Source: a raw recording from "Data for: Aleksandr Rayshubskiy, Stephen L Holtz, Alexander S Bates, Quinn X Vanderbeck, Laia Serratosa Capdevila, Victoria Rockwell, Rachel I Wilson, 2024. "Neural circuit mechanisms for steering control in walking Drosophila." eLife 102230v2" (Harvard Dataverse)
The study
The archive holds 177 two-photon volumetric trials of the Drosophila central complex, from four experimental and four control flies. File labels suggest GCaMP6f in E-PG compass neurons and pump puffs (presumably ATP) meant to activate P-EN1 neurons through the ATP-gated channel P2X2; controls lack the P-EN1 driver. All of this is inferred.

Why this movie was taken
It is one trial of many, experimental fly 23, trial 18, not chosen for what it shows. The fly is inferred to be tethered on a ball; walking is not shown. Top: green is channel 1 (inferred GCaMP6f), magenta the red detector (source unknown). Bottom: green dF/F of the same field, black-red-yellow-white for 0 to 2.0, relative to each pixel's 20th percentile. 250 frames, 0.2421 s each, 0 to 60.5 s. Inferred puffs at 11.1, 19.0, 33.4 and 46.2 s; substance, dose and site unrecorded. Each frame averages 3 volumes of 16 planes, so depths overlap. Smoothed, no motion correction: brain movement can change dF/F, and mottling in dim areas may be noise. The neuropil is not named; orientation and scale are unknown.

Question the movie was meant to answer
Does the green signal change during the trial, where, and does any change relate in time to the puffs?

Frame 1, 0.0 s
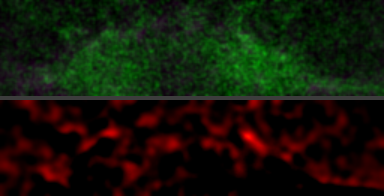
E-PG neurons form the fly's compass. Each one links a wedge of the ellipsoid body to a glomerulus of the protocerebral bridge, and in other work mutual excitation plus broad inhibition confines their activity to one bump in the ring, copied as a peak on each side of the bridge. P-EN1 neurons receive this signal in the bridge, combine it with turning signals and project back to the ring with an offset, pushing the bump around as the fly turns. If the labels are read correctly, the puffs deliver ATP to open P2X2 cation channels in P-EN1 cells, testing whether forcing those cells to fire relocates the E-PG bump; GCaMP6f reports the resulting calcium.

Eleven seconds before the first inferred puff, the labelled neuropil is near its own baseline. GCaMP6f fills two broad lobes with a dimmer zone between them, possibly the two halves of the bridge, though the region is unnamed. Calcium is modestly raised in a short oblique strip along the outer shoulder of one lobe, with a weaker patch on the other's upper margin. These could be paired compass peaks, but both lie on edges where brain movement would mimic a rise, and similar mottling occurs outside the lobes. No bump is established yet.

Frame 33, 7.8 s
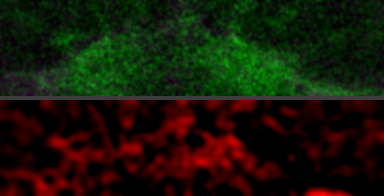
The E-PG neurons, if the labels are right, are already active before any puff. By 1.2 s calcium has risen through the interior of one lobe, with GCaMP6f visibly brighter; dF/F peaks at about 1.3 at 1.7 s, holds for roughly a second and drops by 2.7 s. A weaker, patchy rise returns between about 5 and 7.5 s, and what remains at 7.8 s lies nearer the midline. The opposite lobe shows no comparable rise.

This lopsidedness weakens my suggestion of two bridge halves, where an E-PG bump should appear on both sides (PMC5440168); a bump on one side of the ellipsoid body, seen obliquely, would fit better. Because the signal fills the lobe's interior, it is more convincing than the initial edge strip, which did not persist and was probably movement or noise, though a depth shift remains possible. The fluctuation probably reflects the compass's own changes in activity or a small bump shift, perhaps with turning. Any puff response must exceed these spontaneous swings.

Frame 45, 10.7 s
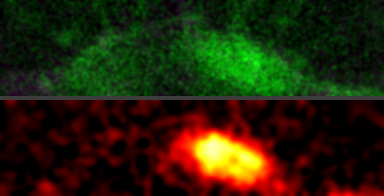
The E-PG neurons of the active lobe fire a strong burst just before the inferred puff at 11.1 s. A weak rise at 8.3 s subsides, calcium climbs again at 9.7 s to a dF/F a little above 1, collapses by 10.2 s, and at 10.7 s nears 2 in the lobe's core. The 10.7 s burst also reaches closer to the midline than the one at 9.7 s, so neighbouring wedges were probably recruited.

GCaMP6f brightens through the lobe's interior while the opposite lobe stays quiet and looks slightly dimmer, as a single bump with broad inhibition would predict. A whole-brain shift explains this poorly, though a local depth change remains possible. The quick collapse suggests brief bursts, roughly as fast as GCaMP6f can follow.

If the puff time is right, this burst is not ATP-driven; in other work bump strength rises with walking and turning, a plausible cause here. An error of half a second would reopen the question.

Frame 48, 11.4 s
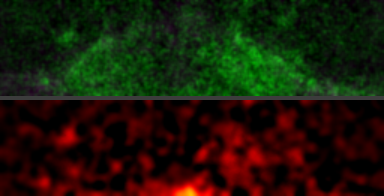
The E-PG neurons of the active lobe lose their calcium burst within about a third of a second of the inferred puff at 11.1 s. Strong activity persists at 10.9 s, and by 11.2 s it has contracted away from the midline, though its core still exceeds a dF/F of 1. By 11.4 s only patchy, low signal remains there, while a new focus near 1 appears close to the midline, cut off by the field edge.

This could be the bump jumping to other wedges as ATP-driven P-EN1 cells excite them and inhibition silences the old site. However, a similar collapse came before the puff, and the opposite lobe shows no clear new peak. The last drop, with a half-time near 0.14 s, is fast for GCaMP6f, whose half-decay was about 0.4 s in strongly driven fly motor boutons (PMC4846379). The outlines of the neuropil hold still through the switch, so a sideways shift of the brain does not explain it, but a change of depth could still contribute. Whether the new focus persists and travels will help separate these.

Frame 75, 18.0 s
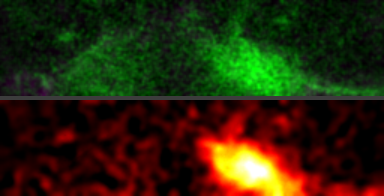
The E-PG bump probably swings through the midline site to the other side of the compass after the puff, then returns. The midline focus strengthens to a dF/F near 2 at 11.9 s, persists at 12.6 s and is almost gone by 13.1 s. The opposite lobe then lights up at 13.3 s and nears 2 at 13.6 s while the original lobe sits at its baseline, and the new peak drifts outward from the midline as it fades. The neuropil outlines stay in place during this switch, so a bump travelling around the ring fits better than the depth artefact I considered at 11.4 s, and strengthens the ellipsoid-body reading.

A thin strip on the original lobe's outer shoulder also brightens in place from 11.6 to 12.8 s, alongside the focus. It may be a real calcium rise in processes there or a local depth change.

The opposite lobe is fading by 14.6 s, and neither interior is strongly active at 15.8 s. The bump may be weak or outside the field; rims along both lobes then mark real brain movement. The original lobe recovers to about 1 at 17.0 s and approaches 2 or more at 18.0 s.

ATP-driven P-EN1 input could have started the displacement, but a turn could too. The return precedes the 19.0 s puff, perhaps from turning or sensory cues re-anchoring the compass.

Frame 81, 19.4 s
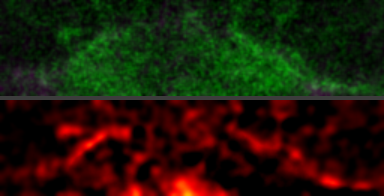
The E-PG bump leaves the active lobe again right after an inferred puff, and activity reappears near the midline, repeating the 11.1 s sequence. Calcium sags between 18.0 and 18.7 s but rebounds to a dF/F near 2 at 19.0 s. It then falls to well below 1 by 19.2 s, and by 19.4 s the lobe's interior is at baseline while a focus a little above 1 appears near the midline, cut off by the field edge.

The repetition makes a chance turn less likely. It fits ATP-driven P-EN1 cells exciting offset wedges while inhibition silences the old site, with GCaMP6f decay probably lagging the true silencing. Puff-induced movement would repeat too, and thin rims along both lobes at 19.4 s suggest some. They are not evident at 19.2 s, however, when about half of the lobe's extra signal has already gone, so movement is a weaker explanation for the collapse itself. A swing into the opposite lobe has not yet followed.

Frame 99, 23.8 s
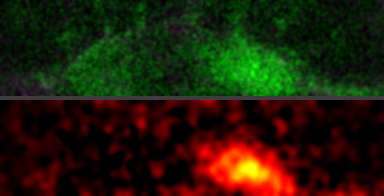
The E-PG bump probably stays displaced for about four seconds, then returns to the lobe it left. Calcium near the midline reaches a dF/F of about 1.5 at 19.9 s, remains around 1 at 20.2 and 20.9 s, fades by 21.6 s and is nearly gone by 22.4 s. Meanwhile the active lobe's interior sits at or below baseline, as inhibition from a bump elsewhere would predict, then is barely above it at 23.1 s. By 23.8 s it rises to about 1.4, with GCaMP6f clearly brighter.

The midline focus outlasts the rims seen at 19.4 s, so a brief puff-induced movement does not explain it well. A strip on the active lobe's outer shoulder brightens and fades alongside the focus without the brain moving, as after the first puff, so it is probably part of the same response or a local depth change. The opposite lobe never lights up, so the first puff's full swing is not repeated. As the focus fades, the bump may weaken or slip beyond the field edge.

Both puffs now end with a return to the same lobe. In other work, flies whose virtual heading is suddenly shifted often turn back to their previous heading (PMC10881393); that or re-anchoring by sensory cues could explain this, but walking is not shown.

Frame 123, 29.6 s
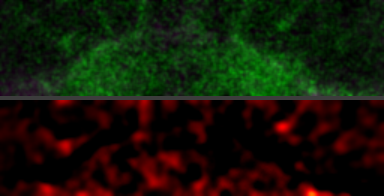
The E-PG bump stays in the lobe it returned to but waxes and wanes there without any inferred puff, fires one last brief burst, then drops out. Calcium peaks at or above a dF/F of 2 at 24.8 s, sinks to about 0.5 by 26.7 s, partly recovers to around 1 at 27.7 and 28.7 s, jumps to about 1.7 at 28.9 s, and falls to baseline by 29.6 s. Because the first decline and recovery happen in place, they probably reflect changing drive to a stationary bump, perhaps from changes in walking speed.

The final loss could be the bump moving to other wedges, but no strong peak replaces it. Only faint, patchy calcium appears between the lobes, and a small spot lies at the active lobe's outer edge. GCaMP6f falls below baseline along the outer shoulders of both lobes together, and the neuropil has shifted toward the nearby field edge at 29.6 s. Most of the fall is already complete before that shift, so the loss of firing is probably real.

I leaned too heavily on repetition at 19.4 s: the lobe can also fall silent without a puff, leaving the quick midline focus as the more distinctive puff-linked feature.

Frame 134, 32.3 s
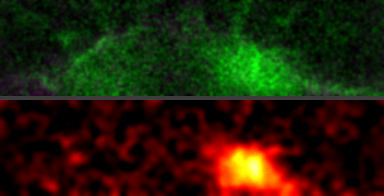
The E-PG neurons of the active lobe stay quiet for about two seconds, then fire a strong burst about a second before the next inferred puff. Calcium sits at or below baseline through 31.8 s, but by 32.3 s dF/F is near 2 in the core and GCaMP6f brightens throughout the lobe's interior. The opposite lobe remains quiet, again consistent with a single bump.

During the silence, only a weak patch near the midline at 30.1 s and faint mottling in the opposite lobe appear, so a relocated bump is not evident. The bump may have weakened in place, as E-PG activity can when a fly stands still, or lain outside the field. Rims along both lobes at 31.1 and 31.3 s suggest brain movement, but have largely gone by 31.8 s and cannot explain the interior burst.

This return without a puff weakens my suggestion at 23.8 s that returns reflect correction of forced shifts; the lobe may simply be where activity often settles.

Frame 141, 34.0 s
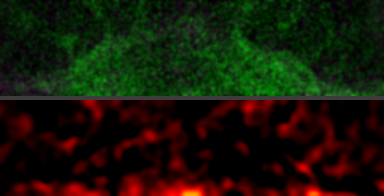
The E-PG bump leaves the active lobe after a third inferred puff, and a midline focus appears again. Calcium first climbs past a dF/F of 2 at 32.6 s, then falls to between 1 and 2 by 33.5 s. The decline therefore begins before the 33.4 s puff, and the puff cannot have started it. The abrupt step comes afterward: the lobe's interior is near baseline by 33.8 s, when small foci first appear near the midline, and the midline focus exceeds 1 at 34.0 s.

Three such sequences in three puffs strengthen the link to ATP-driven P-EN1 input, which probably excites offset wedges while inhibition silences the old site. However, the drop is fast for GCaMP6f decay. At 34.0 s a weaker rise also runs along the field edge beneath both lobes, with a spot at the active lobe's outer end, so puff-induced movement probably contributes. Persistence of the midline focus beyond that strip would favour a displaced bump.

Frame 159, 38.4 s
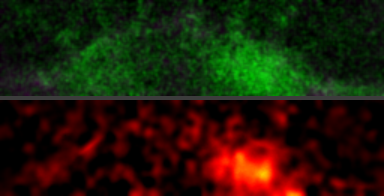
The E-PG bump probably stays displaced near the midline for about two seconds after the third puff, then re-forms in the lobe it left. At 34.7 s the midline focus strengthens to a dF/F of roughly 1.5 while the rest of the bottom-edge strip fades, meeting the test I set at 34.0 s, and the active lobe's interior stays at baseline. The focus weakens at 35.5 s and is gone by 36.2 s.

However, rims along both lobes' shoulders also peak at 34.7 s and fade alongside it, so the brain is probably moving. That shift could carry normally hidden, active tissue into view, inflating the focus; its presence before the rims argues against movement alone.

The lobe's calcium rises weakly at 36.9 s, lapses at 37.7 s, then exceeds 1 at 38.4 s with brighter GCaMP6f. The faltering return suggests E-PG excitation rebuilding unsteadily, about five seconds after the puff, as after the second. The opposite lobe never takes over.

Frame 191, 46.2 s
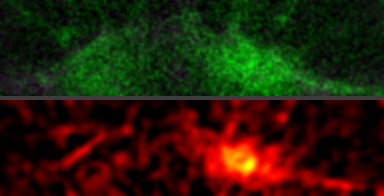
The E-PG bump keeps returning to the same lobe for nearly eight seconds after re-forming, rising and falling in strength, once almost to baseline, without settling anywhere else. Calcium climbs to about 2 at 39.4 s, sinks to about 0.5 at 41.1 s, reaches 2 or more between 42.0 and 42.8 s with GCaMP6f clearly brighter, and is still above 1.5 at 43.5 s. It then collapses into patchy signal of 0.5 or less at 44.5 to 44.7 s, rebounds above 2 by 45.4 s, and stands at about 1.4 at 46.2 s. As at 24.8 to 28.9 s, this probably reflects varying drive to a nearly stationary bump, perhaps from walking. The neuropil holds still during the 44 s lapse, so those swings are probably real firing changes. Rims at 39.6 and 46.2 s and a shift near 45.5 s mark brain movement, so the core's small step toward the midline at 46.2 s need not be bump motion.

No midline focus appears in this puff-free stretch, even when the lobe nearly falls silent, supporting its link to the puffs. However, all four puffs find this lobe active, so some later declines would be expected by chance. At 46.2 s, the inferred time of the fourth puff, no displacement is visible yet.

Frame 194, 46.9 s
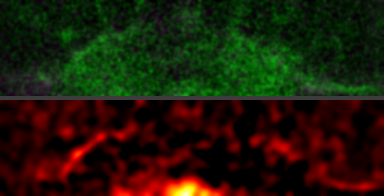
The E-PG bump leaves the active lobe after the fourth inferred puff and reappears near the midline, so all four puffs are now followed by this sequence. The lobe's calcium is still near a dF/F of 1 at 46.4 s, drops to patchy, low levels by 46.7 s and reaches baseline or below by 46.9 s. The midline focus is small at 46.7 s but nears 2 at 46.9 s, about as strong as after the first puff, with a weaker arm toward the opposite lobe. GCaMP6f there more than doubles, gaining about as much signal as the active lobe loses, so the focus is not merely a ratio inflated by a dim baseline.

The lobe falls before the focus is strong, as after the earlier puffs: at 46.7 s it has lost about half its extra signal while the focus has gained about a third, although GCaMP6f normally rises faster than it decays. ATP-driven P-EN1 cells may therefore recruit inhibition before the new bump is established, or the new bump may begin beyond the field edge.

The rim along the opposite lobe's shoulder was already present while the active lobe was bright, so the movement it suggests cannot alone explain the switch. A further depth shift could still contribute to the abrupt drop.

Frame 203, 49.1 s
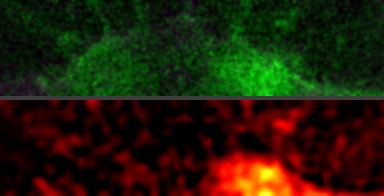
The E-PG bump holds near the midline for about two seconds after the fourth puff, then returns to the lobe it left. The midline focus peaks at a dF/F of about 2 at 47.1 s and remains strong through 48.1 s, while the active lobe's interior sits below baseline, consistent with broad inhibition. At 47.6 to 47.9 s activity also spreads weakly along the base of the opposite lobe, but that lobe never takes over.

By 48.4 s the focus has weakened into a low strip reaching the active lobe's base. Calcium in the lobe then climbs to about 1 at 48.6 s and beyond 1.5 at 49.1 s, with GCaMP6f clearly brighter. The strongest point moves from the midline through the lobe's base and outward over these frames, so the bump probably slides back through intermediate wedges, though fading and re-forming could look similar.

The strip on the active lobe's outer shoulder, which brightened after the puff as it did after the earlier ones, barely changes while the focus fades and the interior recovers, so brain movement alone explains this switch poorly. Return takes about 2.5 s even though the focus is stronger than after the second and third puffs, so their five-second delay was not a fixed recovery time. Recovery probably depends on ongoing turning or sensory input as well as the lingering drive.

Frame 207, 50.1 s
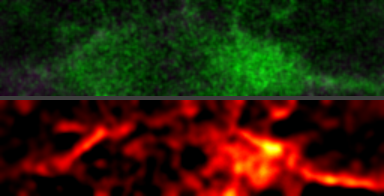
The E-PG bump stays in the lobe it returned to but loses strength within the second, so the return holds and no new displacement follows. The lobe's calcium falls from above a dF/F of 1.5 at 49.1 s to a little under 1 by 49.6 and 49.8 s, with GCaMP6f dimmer through the interior, then partly recovers to about 1 in patches at 50.1 s. The opposite lobe's interior stays quiet and no midline focus appears. As in earlier puff-free stretches, this probably reflects changing drive to a nearly stationary bump.

The peak near 2 on the lobe's upper margin at 50.1 s is probably not newly recruited wedges. Rims sharpen along both lobes from 49.8 s, and the process trailing from the active lobe's outer end shifts the same way as the lobe, away from the nearby field edge, so the brain has probably moved. That movement may also exaggerate the dip and the patchiness, making small bump shifts unreadable here.

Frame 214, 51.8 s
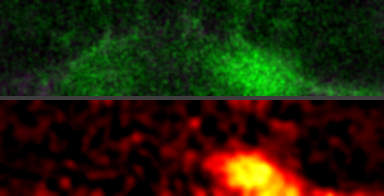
The E-PG bump regains strength in the same lobe about five seconds after the fourth puff, with no new displacement. Calcium in the lobe's core holds at a dF/F of about 1 through 51.0 s, then climbs past 1.3 at 51.3 s and reaches about 1.5 at 51.5 and 51.8 s, while GCaMP6f brightens through the interior. The opposite lobe's interior stays quiet, and no midline focus appears. This probably reflects renewed drive to a nearly stationary bump, perhaps from walking, with mutual excitation among E-PG cells helping it build.

The margin peak from 50.1 s fades with the rims, supporting movement rather than newly recruited wedges. The rims have largely weakened by 51.0 s, before most of the interior rise, so the brain settling back explains that rise poorly. By 51.8 s, however, the lobe and its trailing process sit closer to the field edge, so the bump's apparent spread toward the lobe's outer base may be partly movement.

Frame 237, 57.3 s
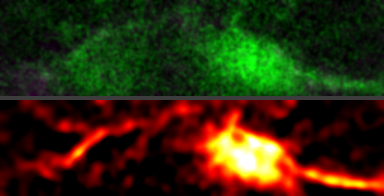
The E-PG bump peaks, fades in place over about two seconds, then rebuilds within one second to one of its strongest levels, without an inferred puff. The active lobe's calcium reaches a dF/F near 2 at 52.0 s, falls to about 0.4 by 54.2 s, and then exceeds 2 from 55.4 s through 56.4 s, with GCaMP6f brightening through the interior. No midline focus appears and the opposite lobe's interior stays quiet, so the bump probably gains and loses drive rather than moving. Renewed walking could supply that drive, with mutual excitation among E-PG cells speeding the rebound.

The burst spans most of the lobe at 56.4 s, when the opposite lobe's rim is faint, so movement explains it poorly. By 57.3 s that rim is strong, and the lobe and its trailing process have shifted away from the field edge. The bright process and the thin neurite at the lobe's upper margin therefore probably reflect brain movement, at least in part, rather than newly recruited neurons.

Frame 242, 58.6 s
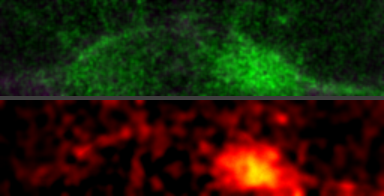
The E-PG bump weakens gradually in the same lobe, again without an inferred puff. The lobe's calcium falls from a dF/F of about 2 at 57.3 s to roughly 1.5 in the core by 57.8 to 58.3 s, then to a little above 1 at 58.6 s, with GCaMP6f dimmer through the interior. No midline focus appears and the opposite lobe's interior stays quiet, so E-PG firing probably tapers as drive declines rather than moving to other wedges. A fade this slow outlasts GCaMP6f's own decay, so the cells probably keep firing at a falling rate, unlike the abrupt losses after the puffs.

The opposite lobe's rim, the thin neurite and the trailing process all fade together, supporting my view that movement exaggerated them at 57.3 s. The lobe also settles back toward the field edge, so the bump's contraction from its upper margin is probably partly movement; the core's dimming is less easily explained that way.

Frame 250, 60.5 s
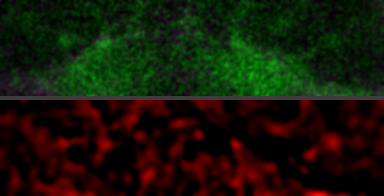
The E-PG bump fades almost to baseline as the trial ends, with no inferred puff since 46.2 s. The active lobe's calcium nearly halves from a dF/F a little above 1 at 58.6 s to about 0.7 by 58.8 s, flickers weakly until about 60.0 s, then sinks into the mottling by 60.5 s. No midline focus or clear rise in the opposite lobe replaces it, so the bump probably loses drive, perhaps because the fly slows, though it could lie outside the field.

That first one-frame drop corrects my contrast at 58.6 s: abrupt losses also occur without a puff. By 60.5 s the trailing process sits closer to the field edge and the active lobe's outer shoulder falls below baseline, so movement probably exaggerates the final loss.

Over the whole trial, silence of the lobe alone therefore says little; a prompt, lasting midline focus after all four puffs, and at no other time, is the better evidence for ATP-driven displacement. Trials from two control flies without the P-EN1 driver show no puff-locked relocation, while trials from two other experimental flies do, so a bare pressure artefact is less likely.

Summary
E-PG neurons form a heading compass in which recurrent excitation and broad inhibition, known from other work, keep activity in one bump. ATP-driven P-EN1 cells should push that bump to offset wedges. Here, if the labels are right, GCaMP6f shows E-PG calcium usually concentrated in one lobe, probably one side of the ellipsoid body; another fly with the same labels shows a ring with a dark centre in a similar view. The lobe was already active before any puff (bursts at 1.7 and 10.7 s).

After each inferred puff (11.1, 19.0, 33.4 and 46.2 s) this lobe fell quiet and a focus appeared near the midline within about 0.3 to 0.7 s. The focus lasted roughly 1.7 to 2.4 s. A strip on the lobe's outer shoulder brightened with it. Activity took over the opposite lobe only after the first puff (13.6 s); after the fourth it spread weakly along that lobe's base. It returned to the original lobe by 17.0, 23.8, 38.4 and 48.6 s.

Without puffs, the bump waxed and waned in place, vanished from about 29.6 to 31.8 s, lapsed near 44.5 s and faded by 60.5 s. Those changes probably reflect varying drive, perhaps from walking.

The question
Yes, the signal changes, and one change is tied to the puffs. E-PG calcium varies mainly inside one lobe, and a midline rise follows all four puffs (11.4, 19.4, 34.0 and 46.9 s) and occurs at no other time. Shifting the puff times at random reproduces such agreement in only about 1% of cases. Its persistence at 20.9, 34.7 and 48.1 s supports a real response, and around the first puff the neuropil hardly shifts.

The lobe's silencing is weaker evidence. It was active at every puff, its third decline began beforehand, and it also dropped out unprompted at 29.6 and 44.5 s. The focus is cut off by the field edge, and brain movement at 19.4 and 34.7 s could alter it there.

Trials from two control flies without the P-EN1 driver show no puff-locked relocation over 17 puffs, whereas trials from two other experimental flies do. This favours P-EN1 activation over a pressure or ATP artefact, but those are single trials, genotype and puff content are inferred, and P-EN1 activity was not recorded.

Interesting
1. E-PG activity reappears at much the same midline site after every puff, and in the two other experimental flies puffs also bring it repeatedly to one site. The pipette may excite a fixed P-EN1 subset, imposing one compass position; alternatively, the bump may start from similar positions each time. The recurrence is fairly certain, its cause is not. Puffing at varied bump positions and pipette sites, with motion correction and a fuller field, would test this.

2. The lobe dims before the midline focus is strong after all four puffs (for example 46.7 versus 46.9 s): when it has lost half or more of its extra signal, the focus has gained a third to a half, although GCaMP6f normally rises faster than it decays. Inhibition may act before the new bump is established. Confidence is moderate in the order and low in the cause, given the hidden edge. Faster imaging, or silencing neurons that inhibit E-PG cells, could test it.

3. The bump repeatedly re-forms in the same lobe, after delays of about 2.5 to 6 s following puffs and at least once without one. After the fourth puff it appears to slide back through intermediate positions. The fly may hold a preferred heading, or sensory cues may anchor the compass. Confidence is moderate that the return is real, low on cause. Recording walking and rotating or removing visual cues would separate these.

